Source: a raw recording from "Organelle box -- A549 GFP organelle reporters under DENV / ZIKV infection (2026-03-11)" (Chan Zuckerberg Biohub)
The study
Live human lung adenocarcinoma A549 cells, each well carrying one GFP-tagged organelle marker, were imaged in 3D every 6 h on a spinning-disk confocal, in two uninfected replicate wells, one Dengue-virus well and one Zika-virus well per marker. It is a general collection for comparing organelles with and without infection.

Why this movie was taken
It is one of 17 uninfected control fields for this marker, from well B5; nobody chose it for what it shows. Left: GFP-tagged EDC4, a marker for P-bodies, as a maximum projection that may not span the cells' whole depth, reduced in size and shown at gamma 0.7 with fixed contrast; the brightest parts can saturate. Right: the same field in label-free phase, one plane, reconstructed from brightfield. 0.353 µm per pixel. Only 4 frames, at 0, 6, 12 and 18 h after the first frame. No virus was added to this well; in infected wells filming began a few hours after virus addition. Cells can move, divide or detach unseen between frames. Bleaching, drift and focus are not corrected. Nuclear and membrane predictions are not shown.

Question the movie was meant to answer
Without virus, how are the EDC4 signal, cell shape and cell coverage arranged, and do they change over 18 h?

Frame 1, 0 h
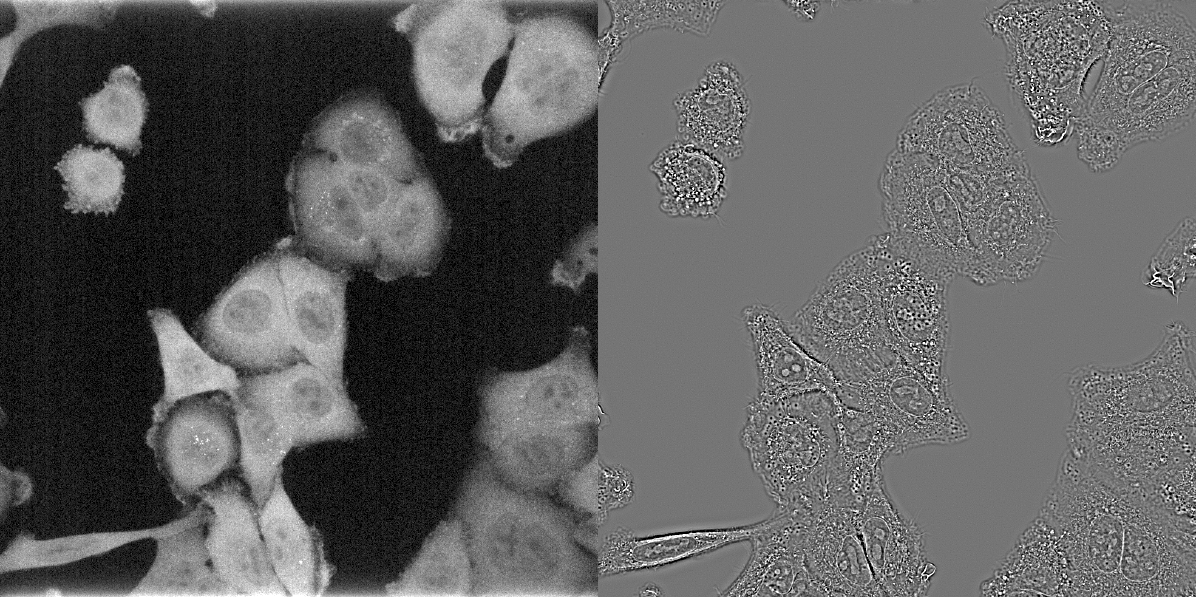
These A549 lung carcinoma cells carry GFP on EDC4, a scaffold that brings the decapping enzyme DCP2 together with its activators. From other work, decapping exposes mRNA to 5'-to-3' decay, and EDC4 exchanges between a dispersed cytoplasmic pool and P-bodies, condensates of repressed mRNA and decay factors. Flaviviruses such as Dengue and Zika can disturb these bodies. This well received no virus, so it shows how much P-bodies and cell arrangement vary on their own.

At the start, most of the EDC4 signal is dispersed through the cytoplasm. Nuclei are dimmer, with still darker patches that match nucleoli in phase. P-body-like puncta are few and uneven: one compact cell with a thin margin carries a tight cluster over its centre, an adjoining cell has scattered spots, and the four-cell island above has fine ones, while many neighbours show almost none. Cell-cycle stage, stress or expression level could explain this; the projection may also miss some bodies.

The cells are subconfluent, spread in cohesive islands with bare substrate between them. One is drawn out into a spindle, and two small, ragged-edged cells sit apart, perhaps poorly attached or retracting. One cell in the central island is packed with granules, possibly lipid droplets or vesicles.

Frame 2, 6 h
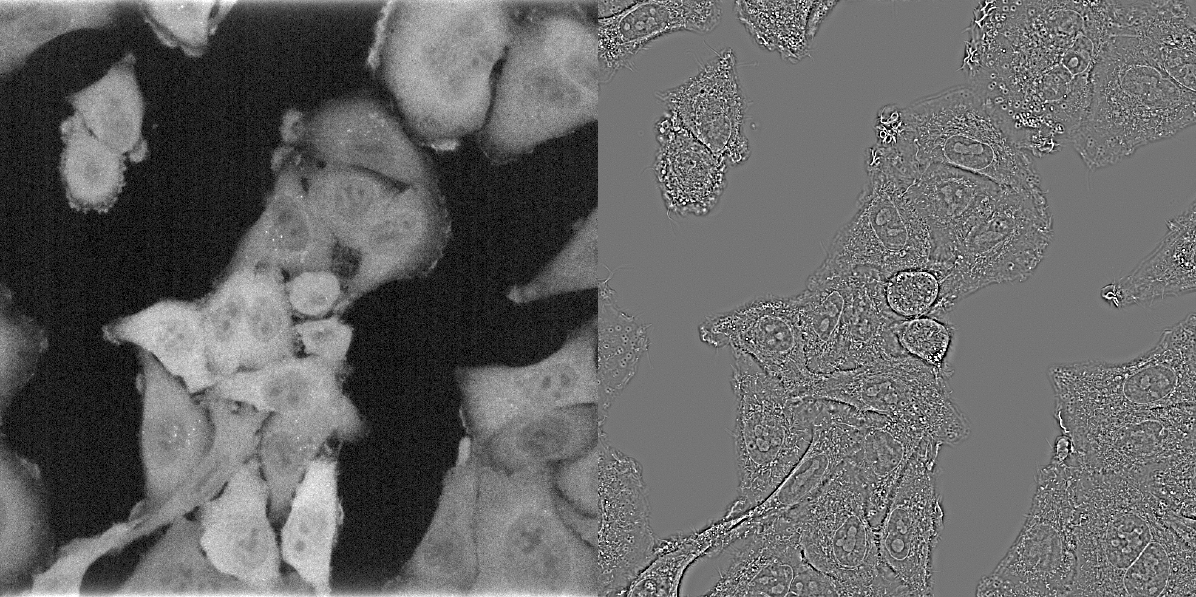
The uninfected cells stay motile and have probably divided, covering about 56% of the field against 44% at the start, while P-bodies remain sparse and uneven from cell to cell. The compact cell with the P-body cluster has flattened into a broad triangle: its puncta persist near the nucleus, but are more scattered and perhaps fewer. Its dispersed EDC4 is a little dimmer, perhaps because the cell is thinner rather than because it lost protein. The adjoining spotted cell and two cells of the upper island also keep their puncta, so this difference between cells can last for hours.

Where two large cells sat in the central island, there are now two closely paired nuclei and two small, rounded cells. At least one parent probably divided, though mitosis itself was missed: the rounded pair already has nuclei with nucleolus-like patches, which fits daughters that have left mitosis but not yet respread. The paired nuclei could be a second division, but no border is visible between them, so a binucleate cell is also possible. The granule-packed cell is no longer recognisable.

The spindle cell has probably crawled into the central island, passing beneath the triangular cell: a similar elongated nucleus now lies about 55 µm further in. A puncta-bearing cell of the upper island has extended to broaden a contact that was only a thin margin before. The isolated pair is now pressed together; one cell has smoothed and sharpened its outline while the other is still ragged, so poor attachment is less likely but not excluded.

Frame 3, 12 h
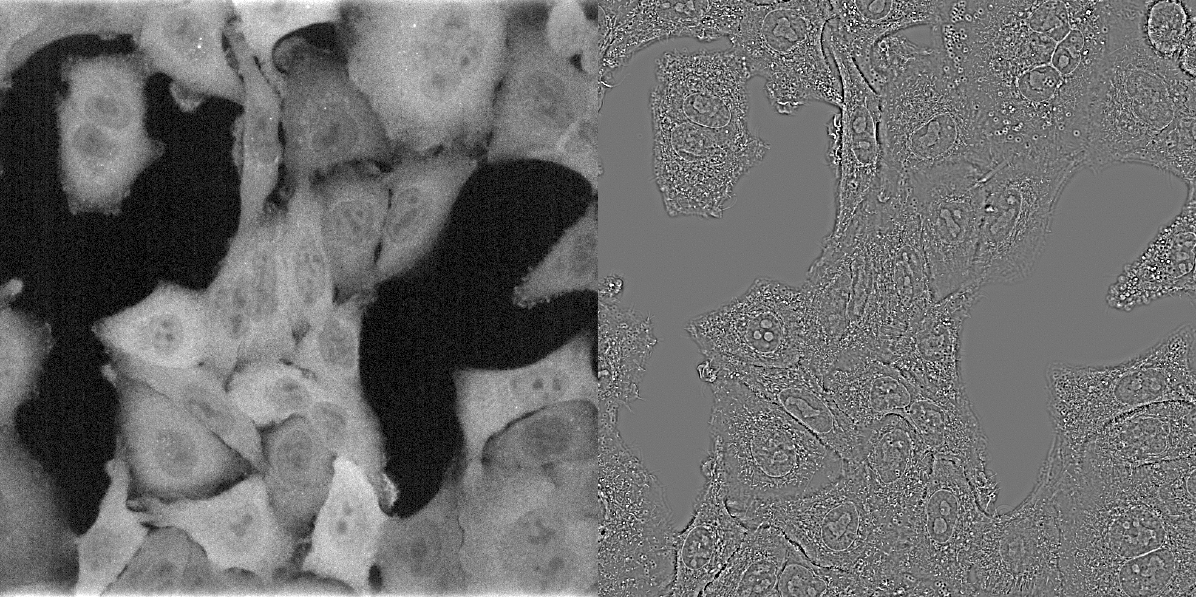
The uninfected cells spread and close gaps, now covering about 71% of the field, while the P-bodies that marked certain cells largely fade. The triangular cell keeps only faint specks near its nucleus, its spotted neighbour has few left, and the cells of the upper island, including the one that bridged the islands, have lost most of theirs. Differences between cells therefore lasted hours but were not fixed. The bodies may have dissolved into the dispersed pool, shrunk below detection or left the projected depth; fading in several cells within one interval could also mean a shared change in conditions. A cell at the top of the field shows crisp puncta, which argues against a field-wide loss of focus, though a local one remains possible. Dispersed EDC4 has hardly dimmed, so bleaching is an unlikely cause.

The two small rounded cells are gone, and flat cells occupy their place. They probably respread, which supports recent division. Two other rounded cells have appeared side by side at the upper edge, perhaps another recent division. The isolated pair has flattened into a broad two-nucleus patch, a sign of sound adhesion. The upper island now joins cells at the top of the field, with a newly apparent narrow cell stretched between them. The brightest cells keep strong dispersed EDC4 with few puncta, so high abundance alone does not produce P-bodies here.

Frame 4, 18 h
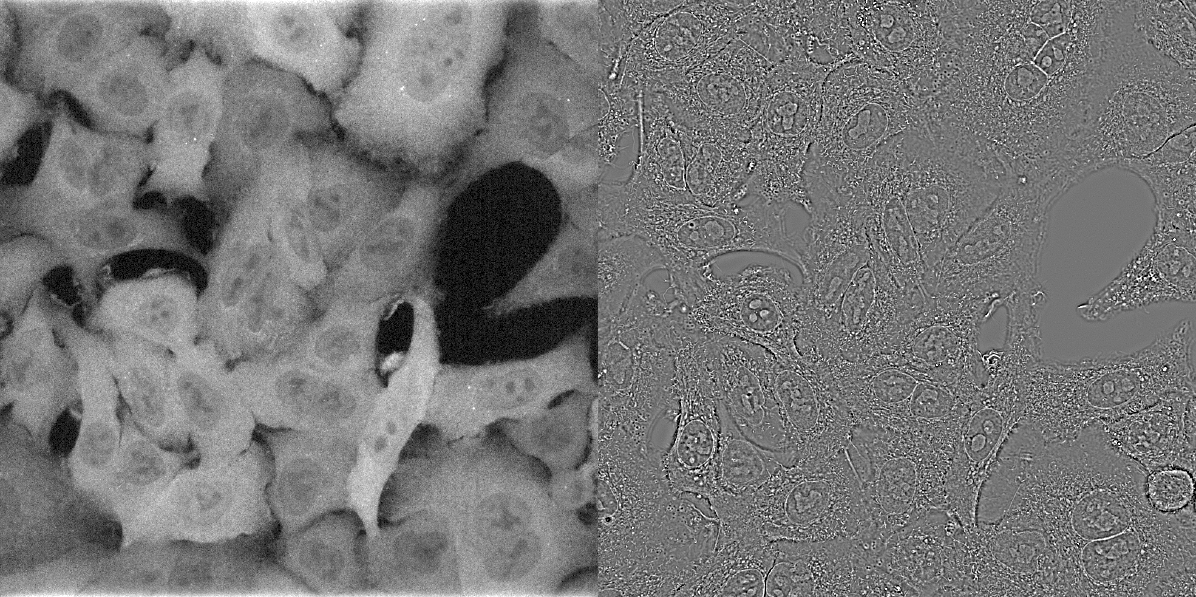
The uninfected cells have nearly closed the sheet, reaching about 90% cover, without a matching rise in P-bodies. The wide gap around the isolated pair is now filled by thin, spread cells, leaving only slits; the bay on the other side has narrowed too, to roughly 2,700 µm². Migration and spreading probably did most of this, with division or cells entering from outside the field possibly adding to it. Near the middle, a bright, pointed cell has become blunter, and the edge facing its remaining crescent gap carries bright shreds, perhaps from recent retraction. Beside the bay, a bright spindle is probably the wedge-shaped cell that was lower down, now elongated and moving into the gap.

EDC4 remains mostly dispersed, and its level still differs between neighbours. A few cells at the top carry crisp, isolated puncta and a cell beside the bay has fainter ones, so P-bodies stay sporadic even in this crowded, virus-free sheet. The rounded cells at the upper edge are gone, with flat cells in their place. One newly visible round cell near the lower edge holds a single punctum beside a narrow EDC4-poor patch, which could be a small nucleus or condensed chromosomes; it may be entering or leaving mitosis, or detaching.

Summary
EDC4 is a scaffold that links DCP2 with its activators [PMC9987799]. From other work, it exchanges between the cytoplasm and P-bodies, condensates of repressed mRNA and decay factors. In these uninfected A549 cells most of the EDC4 stayed dispersed in the cytoplasm, with nuclei dimmer and nucleoli darkest. At 0 h a few cells held puncta, most clearly one compact cell with a central cluster, while the cells sat in islands separated by wide bare substrate. By 6 h that cell had flattened and its puncta were more scattered; two small rounded cells nearby suggest a recent division, a closely paired set of nuclei perhaps another, and a spindle cell had probably crawled into the island. By 12 h puncta had faded in that cell and in most others that first carried them, the rounded cells had probably respread, and the islands had joined cells at the top of the field. By 18 h thin, spread cells had almost closed the sheet, leaving one larger bay and a few small openings, with crisp puncta in only a few cells. Spreading and migration probably closed most of the gap, with division and entry from outside contributing an unknown share.

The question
The movie answers partly. Cell coverage and shape are clear: cells flatten, elongate and fill space, from about 44% cover at 0 h through 56% and 71% to 90% at 18 h. Dispersed, mainly cytoplasmic EDC4 that differs between neighbours is also clear throughout. P-body change is less certain. Puncta faded in the initially marked cells mainly between 6 and 12 h, yet crisp puncta in other cells at 12 and 18 h show that small bodies could still be detected. Local focus and incomplete depth remain possible causes of fading; bleaching is unlikely, as the typical cell signal fell only about 10% in 18 h. Six-hour gaps prevent secure tracking, and one field cannot give the control range: in another field of this well, two cells hold dozens of bright puncta in every frame.

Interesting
1. The compact, clustered cell lost puncta as it flattened, and nearby puncta-bearing cells lost theirs by the same frame. Spreading, cell-cycle progression, recovery from stress or a shared change in conditions could disperse P-bodies, or thinning could merely separate them. Confidence is low because this is a handful of cells. Full-depth imaging every few minutes, with a cell-cycle reporter and DDX6 or DCP1A staining, could separate these.

2. The brightest cells, including the pointed cell at 6 and 12 h and the spindle at 18 h, have few puncta, whereas the puncta-rich pair in the other field of this well has dimmer dispersed EDC4 than its neighbours. Condensation may be limited by repressed mRNA or partner proteins rather than by EDC4, and P-bodies may draw down the dispersed pool. The mismatch is moderately clear, but the cause is a guess. Measuring EDC4 against puncta per cell, then raising the partners or blocking translation initiation, would test it.

3. The large cell at the top shows several smooth, nucleus-like outlines in phase at 6, 12 and 18 h, and carries crisp puncta at 12 and 18 h. It may be multinucleate, with P-body number following cell size. Confidence is moderate for several nuclei, since the outlines keep their arrangement, but low for the link to P-bodies. DNA and membrane staining with 3D puncta counts would decide.

